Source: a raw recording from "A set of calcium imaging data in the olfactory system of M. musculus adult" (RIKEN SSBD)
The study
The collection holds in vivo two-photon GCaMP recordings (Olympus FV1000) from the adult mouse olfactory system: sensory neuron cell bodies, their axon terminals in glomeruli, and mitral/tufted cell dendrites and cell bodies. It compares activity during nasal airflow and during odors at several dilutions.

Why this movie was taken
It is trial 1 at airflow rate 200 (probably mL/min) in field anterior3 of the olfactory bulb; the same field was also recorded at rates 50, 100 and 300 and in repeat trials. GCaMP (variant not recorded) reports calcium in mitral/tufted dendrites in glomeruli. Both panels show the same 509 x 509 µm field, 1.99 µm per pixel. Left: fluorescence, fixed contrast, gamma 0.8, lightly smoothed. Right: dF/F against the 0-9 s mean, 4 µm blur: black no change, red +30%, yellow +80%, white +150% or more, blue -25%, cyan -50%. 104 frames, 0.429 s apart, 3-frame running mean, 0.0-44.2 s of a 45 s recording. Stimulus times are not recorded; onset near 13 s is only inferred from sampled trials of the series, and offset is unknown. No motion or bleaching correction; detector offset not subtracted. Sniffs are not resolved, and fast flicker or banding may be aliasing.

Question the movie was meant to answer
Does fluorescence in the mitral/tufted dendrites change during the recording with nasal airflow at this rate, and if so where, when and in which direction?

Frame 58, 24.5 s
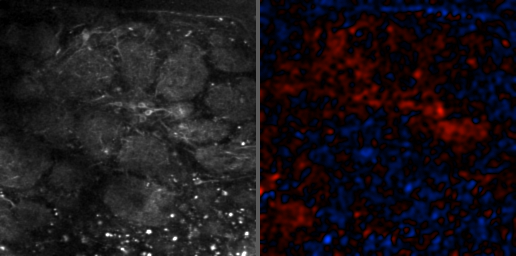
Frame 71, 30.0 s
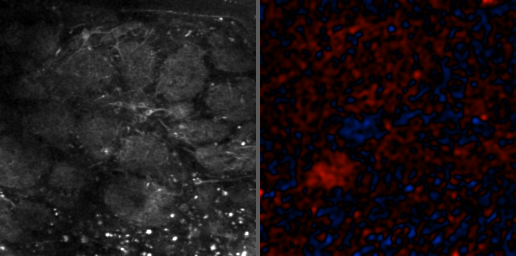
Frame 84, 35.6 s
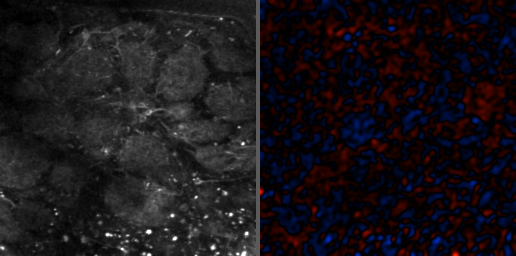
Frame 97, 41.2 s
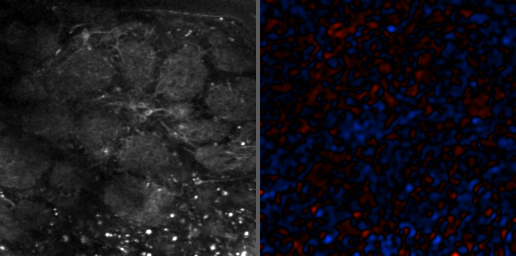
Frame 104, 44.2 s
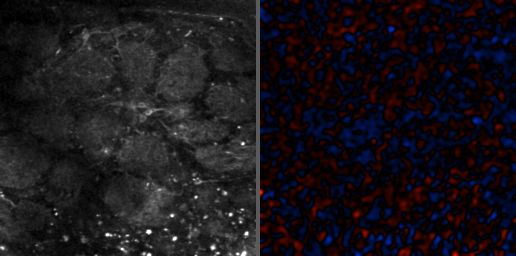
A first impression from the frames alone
Post-airflow bursts favour glomeruli that airflow drove weakly or only briefly. After the main response decays, coherent whole-glomerulus rises appear in the small dim glomerulus (26.2-32.6 s), the central one (about 31.3 s, again near 37.8-39.1 s) and the edge one (31.3-42.9 s). In the maps at 14.2-18.0 s these same territories are among the weakest or earliest to stop, and the edge one seems to be the glomerulus earlier called the weak one near the opposite edge. The strongest responders (elongated, small, corner) stay near baseline. The late map is therefore roughly complementary to the evoked map. Release from lateral inhibition, rebound firing or true off-responses could explain this, as could spontaneous bursts being easier to see where nothing was recently fatigued. The notes treat the bursts one by one and do not state this inverse relation.

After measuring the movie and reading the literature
One glomerulus brightens again after airflow response ends
In all six recordings examined of one mouse smell-centre field, one dim glomerulus brightened a second time a few seconds after the response to nasal airflow had collapsed, but there was no reliable rule that weakly driven glomeruli do this, and the cause is unknown.

Three things could not be tested: airflow duration was never varied, breathing was not recorded, and sensory terminals were not imaged with these cells. The cause of the late brightening is therefore untested, and so is whether it answers the end of airflow or comes a fixed delay after its start.

What is seen: the small dim glomerulus falls to baseline at 24.5 s and then rises to +29% at 30.0 s, against noise of 2% before onset. It rises late in 6 of 6 movies at rates 50, 200 and 300, by 21-31%, and ranks first of 20 glomeruli in five and second in one. In two of the 200 trials the dip before the rise is incomplete (+4% and +8%). No glomerulus met the event criterion before onset in any movie. The central glomerulus met it in 3 of 6 movies and the edge one in 1 of 6, so only one of the three named glomeruli is dependable.

Could processing have made it? The 3-frame running mean smears about 1.3 s, but the Dim rise lasts several seconds and stays above 3 sd in 4-7 of 7 independent frames. Drift is at most 0.4 px, no Dim pixel is clipped, and subtracting surroundings leaves 3.1-5.8 sd per frame. The single optical plane cannot rule out out-of-focus light from glomeruli above or below. An unsubtracted detector offset changes the size of dF/F, not its sign.

The inverse rule is weak. The plateau correlation reaches p<0.05 in 0 of 6 movies and is absent at 50; pixel blocks are positive in 6 of 6; the least driven glomerulus ranks 10th to 16th. In its favour, first peak against late signal is -0.57 (p 0.009) over the 200 trials and survives leaving any one glomerulus out, but not all three named ones (-0.38, p 0.13).

Timing: at 200 and 300 the field falls at 23.2-24.5 s, presumably when airflow stops. In the single movie at 50 it is silent by about 19 s, yet Dim rises at 24.5 s. That argues against simple release from active neighbours. Against a common clock, the central glomerulus rises 3-6 s earlier at 50 than elsewhere.

I withdraw my earlier statement that weak flow gives a larger late rise: it depends on the window, and 200 trials differ among themselves just as coherently.

The nearest paper opened, PMC3578271, shows odor-offset responses in juxtaglomerular neurons. What is left as new is one mitral/tufted glomerulus, in one field, with a repeatable second rise after airflow alone. The probable source paper could not be read.

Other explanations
None of the causes 1-3 has been tested directly; they overlap, so the odds need not sum to one.
1. Resumed breathing or a sniff burst after the pump stops. For: PMC3610170, apparent responses at odor offset with sniff bursts. Against: late ranking differs from the evoked ranking. About 35% as trigger.
2. Odorant or humid air left in the nose. For: PMC6597857 ascribes small post-odor transients to incomplete clearance. Against: no odor intended. About 20%.
3. Release from lateral inhibition or rebound firing. For: N, Central, Q and R lie 0.03-0.06 below baseline at 18-23 s at 50. Against: at 50 the drive is gone about 5 s before Dim rises; undershoot does not predict late size (rho 0.07, n = 20); Dim does not dip clearly. About 20%.
4. Delayed response timed from onset rather than offset. Not excluded: duration was never varied. About 25%.
5. Spontaneous bursts. Under 5% for Dim (6 of 6 movies, same period). About 50% for Edge (main movie only).
6. Trial-to-trial state: the whole field's late level shifts together (200_1 exceeds the mean of the other 200 trials in 18-20 of 20 glomeruli). This explains part of the spread of late rises in the main movie.
7. Processing: see full report. Under 3% for Dim; Central cannot be separated from its surroundings in the main movie.

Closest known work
Nearest: PMC3578271 (passages read): calcium rises at odor offset in juxtaglomerular neurons, proven by varying duration. Same: off-response in the glomerular layer. Differs: interneurons, odor. Left as new: a repeatable second rise in one mitral/tufted glomerulus after airflow alone, without that duration proof.
PMC3610170 (passages read): mitral/tufted GCaMP2; sniff bursts give apparent offset responses; awake, odor.
PMC6597857 (passages read): artificial inhalation; post-odor transients ascribed to incomplete clearance.
PMC13116878 (passages read): stable glomerulus-specific basal activity partly driven by airflow; says Iwata 2017 saw airflow responses of mitral dendrites in about 80% of glomeruli. No offset event in the passages.
PMC4254087 (passages read): spontaneous mitral bursts over 100 s, asynchronous.
PMC3027679 (passage read): nasal flow rate and odor in rat; no post-flow result in the passage.
PMC5719977, PMC11908152, PMC4219419, PMC8275716, PMC8691435: opened, no match for the offset/rebound words.

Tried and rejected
- Flow-rate effect: withdrawn. At 50 the late mean exceeds the 200 average in 19 of 20 glomeruli for 26.2-33 s, but in 13 of 20 for 30-36 s and 11 of 20 for 31-38 s (9 and 6 after end subtraction). One 200 trial exceeds the other 200 trials in 18-20 of 20, so a single trial at 50 proves nothing. 200 against 300: 10-17 of 20, by window.
- General inverse rule: not robust, although the peak correlation survives leave-one-out.
- Undershoot as predictor at 50: none.
- Drift, duplicates, saturation, zero clipping, running mean: excluded for Dim. Surroundings: excluded for Dim, not Central.
- Not tested: remaining trials, airflow duration, breathing, sensory terminals.

